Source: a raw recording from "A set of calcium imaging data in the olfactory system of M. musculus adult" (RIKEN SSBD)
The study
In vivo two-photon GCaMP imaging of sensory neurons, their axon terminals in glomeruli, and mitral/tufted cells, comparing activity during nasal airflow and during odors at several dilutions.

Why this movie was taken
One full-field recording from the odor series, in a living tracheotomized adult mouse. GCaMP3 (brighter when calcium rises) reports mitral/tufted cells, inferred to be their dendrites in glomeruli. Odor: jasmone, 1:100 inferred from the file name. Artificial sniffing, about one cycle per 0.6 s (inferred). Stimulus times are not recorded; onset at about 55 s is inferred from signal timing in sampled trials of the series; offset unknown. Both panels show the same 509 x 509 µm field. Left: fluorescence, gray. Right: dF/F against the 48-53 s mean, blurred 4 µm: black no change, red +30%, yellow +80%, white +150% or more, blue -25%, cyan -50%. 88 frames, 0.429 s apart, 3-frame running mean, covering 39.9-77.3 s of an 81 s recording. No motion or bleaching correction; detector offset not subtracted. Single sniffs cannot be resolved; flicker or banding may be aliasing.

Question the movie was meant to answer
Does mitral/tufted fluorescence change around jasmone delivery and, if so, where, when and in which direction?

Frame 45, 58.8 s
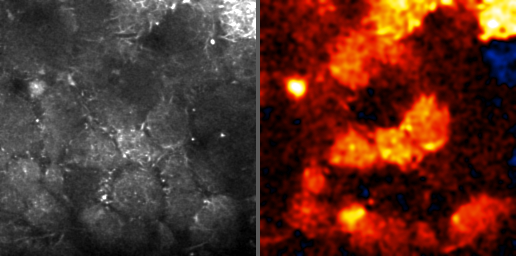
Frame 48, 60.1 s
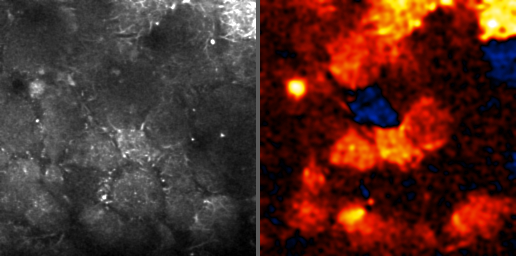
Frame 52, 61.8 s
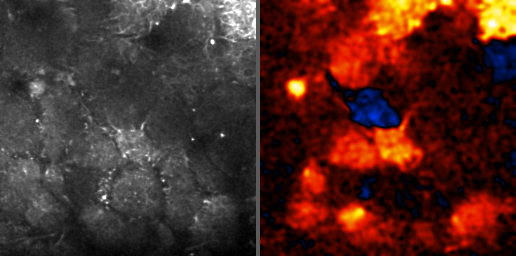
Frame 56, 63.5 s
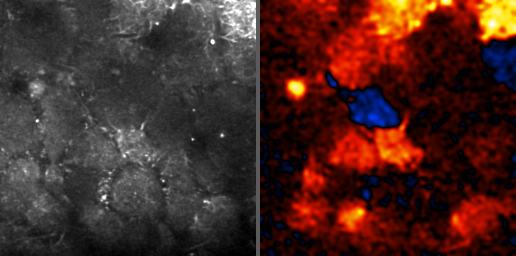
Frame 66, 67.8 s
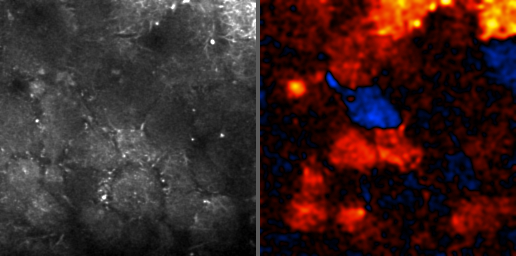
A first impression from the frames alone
Strong excitation turns into a deepening suppression that outlasts the odor response. The frames show GCaMP3 in these tufts rising to about 87%, collapsing to near baseline by 58.8 s, falling below rest by 60.1 s and reaching about 18-19% below rest with no recovery by 77.3 s. The suppression starts while neighbors are still excited and deepens further as their excitation ends at 67.4-70 s. Inhibition driven moment by moment by active neighbors should lift when they shut down, so this points to a slow local cause. Candidates are sensory axons that stop following airflow, long-lasting presynaptic inhibition, or an intrinsic after-hyperpolarization of the tufts. The notes report the same time course in two other jasmone recordings. The domain's sharp outline argues against drift, but a local vascular change could mimic slow dimming and is not excluded.

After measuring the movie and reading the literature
Brief odor burst, then lasting drop below rest
In all three recordings of one mouse brain field, a single odor-processing unit brightens strongly for about two seconds when jasmone arrives, then dims below its resting level within about four seconds and stays there for at least eight to ten seconds after its neighbors' odor responses end; the cause was not tested.

The cause is untested: no sensory axons, airflow pause, receptor block, static fluorophore or odorless control is available. What is seen is one domain, in one field, in 3 of 3 jasmone trials.

That domain, the upper central glomerulus, brightens by 62-86%, collapses with a time constant of 1.0-1.2 s, crosses rest at about 59 s and stays 18-24% below rest to the end of the excerpt. Pre-odor noise is 1-2%. Of 82 strongly excited tiles, only 7, all in this domain, fall below rest during odor; the same test before odor finds none of 400.

Optical causes are unlikely but not closed. Drift is subpixel, although my control shift was under-read; the ring glomerulus next door keeps texture and brightness; borders with excited neighbors flip sign sharply. Running mean, blur and baseline window cannot make the dip, and the gray panel shows it as well.

Two parts of the first reading change. The extra fall at 67-70 s is mostly haze: adjacent non-responding tissue loses the same four to five counts, and corrected suppression is level from 62 s, with slight deepening left in J3 if the ring is used instead. And neighbors do not all shut down: the left domain stays 21-32% above rest and the right one turns on after 70 s, so lateral inhibition is not refuted as the reader argued.

The pattern fits loss of a resting drive. During odor the corrected level is the same in all three trials (11.3, 11.1, 11.3 counts) though resting levels differ (30.9, 28.4, 24.3). This is suggestive only: other, still excited domains also keep nearly constant levels, late levels vary more (13.0, 11.9, 11.2), and background baseline fell too. Burst size does not predict the dip across tiles or trials, which speaks against simple after-hyperpolarization. I infer silenced or adapted input at about 50% overall, sensory axons favored, with sustained interglomerular inhibition next at about 30%.

The nearest paper opened, PMC8059884, reports biphasic glutamate input in 3.5% of glomerulus-odor pairs, over shorter windows. Burst then silence is known in receptor neurons lacking OMP, but wild-type ones did not silence (PMC7198493). What remains new is the duration: a level suppression for about 18 s without clear recovery. The source paper was not readable; the file name implies that Figure S4A-B uses the recording, and it may already show this. A reproducible observation of a known kind, with the cause open.

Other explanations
1. Sustained interglomerular inhibition (about 30%). For: the left neighbor stays excited throughout and the right one turns on after 70 s, so the first reader's argument fails. Against: corrected suppression does not move when the right neighbor switches on or many others shut down; PMC8059884 found little evidence for lateral or feedforward M/T suppression. Untested.
2. Presynaptic GABA-B inhibition (about 7%). Against: M/T suppression survived CGP35348 (PMC8578712), with briefer odors. Untested.
3. Intrinsic after-hyperpolarization (about 8%, counted within the 18% postsynaptic share). For: follows a burst; shallower post-odor dips occur in other excited domains (23 of 82 tiles). Against: across excited tiles, peak does not predict late dip (r 0.21, 0.12, 0.00), larger-peaked domains do not dip during odor, and the dip is largest in J1, where the peak is smallest.
4. Local blood absorption, focus change or bleaching (about 8%). Against: opposite-sign sharp borders, steady ring texture, subpixel drift, loss proportional to local brightness. For: no static fluorophore, shift estimates may be under-read, small z movement not measured.
5. Neighbor haze: explains the second step at 67-70 s, not the dip, because haze is positive during odor.
The remaining 5% is unassigned.

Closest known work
NEAREST: PMC8059884 (opened, passages). Same: glutamate input to M/T dendrites in vivo can be biphasic, excitation and suppression, in 3.5% (26 of 748) of glomerulus-odor pairs; strong odor gives adapting input; M/T calcium suppression is mirrored by glutamate. Differs: odors of 2-4 s, and suppression measured only to 0.5 s after odor. Left as new: a level suppression lasting about 18 s to the end of the file, in one domain.
PMC7198493 (opened, passages). Same: burst then silence; OMP-KO receptor neurons burst 1.7 s on a puff, then are suppressed 4.7 s; recovery takes tens of seconds when PDE is blocked. Differs: mutant or drug-treated neurons; wild-type neurons did not silence.
PMC8578712 (opened): M/T suppression survives GABA-B block.
PMC13116878 (opened): glomerular basal activity falls with nostril plugging; no burst-then-loss in passages read.
PMC3578271 (opened): OFF and INHIBITED juxtaglomerular cells; brief odors.
PMC4585128 (opened): minutes-long habituation to a later odor, mainly peripheral; not reduced resting level.
PMC6597857 (opened): inhalation-linked M/T suppression. PMC11908152 (opened): suppressed and non-monotonic M/T glomeruli. PMC3610170, PMC8275716 (opened): no matching sequence in passages read. Economo et al. 2016 was not returned.

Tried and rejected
Deepening at odor offset as biology: rejected for the most part, matched by adjacent non-responding tissue. Leak from the lower neighbor alone: no consistent gradient with distance. Bleaching, clipping and lateral drift: not supported. Common floor as a domain-specific signature: weakened, as several excited domains also keep their odor-period level while baselines vary. Burst size setting the dip: not supported across tiles or trials. Cell-like element and domain sharing pre-odor fluctuations: inconsistent. Bright puncta as focus control: two saturated, others dim or variable. Slow decay of the right domain: fitted floor unreliable. Could processing make it? The 3-frame mean and 4-um blur cannot create an 18-s dip; the colour map is clipped and offset-biased, but the gray panel shows the dip too, and changing the baseline window changes it little. The excerpt ends at 77.3 s, so recovery time is unknown. One further search was refused, none left.

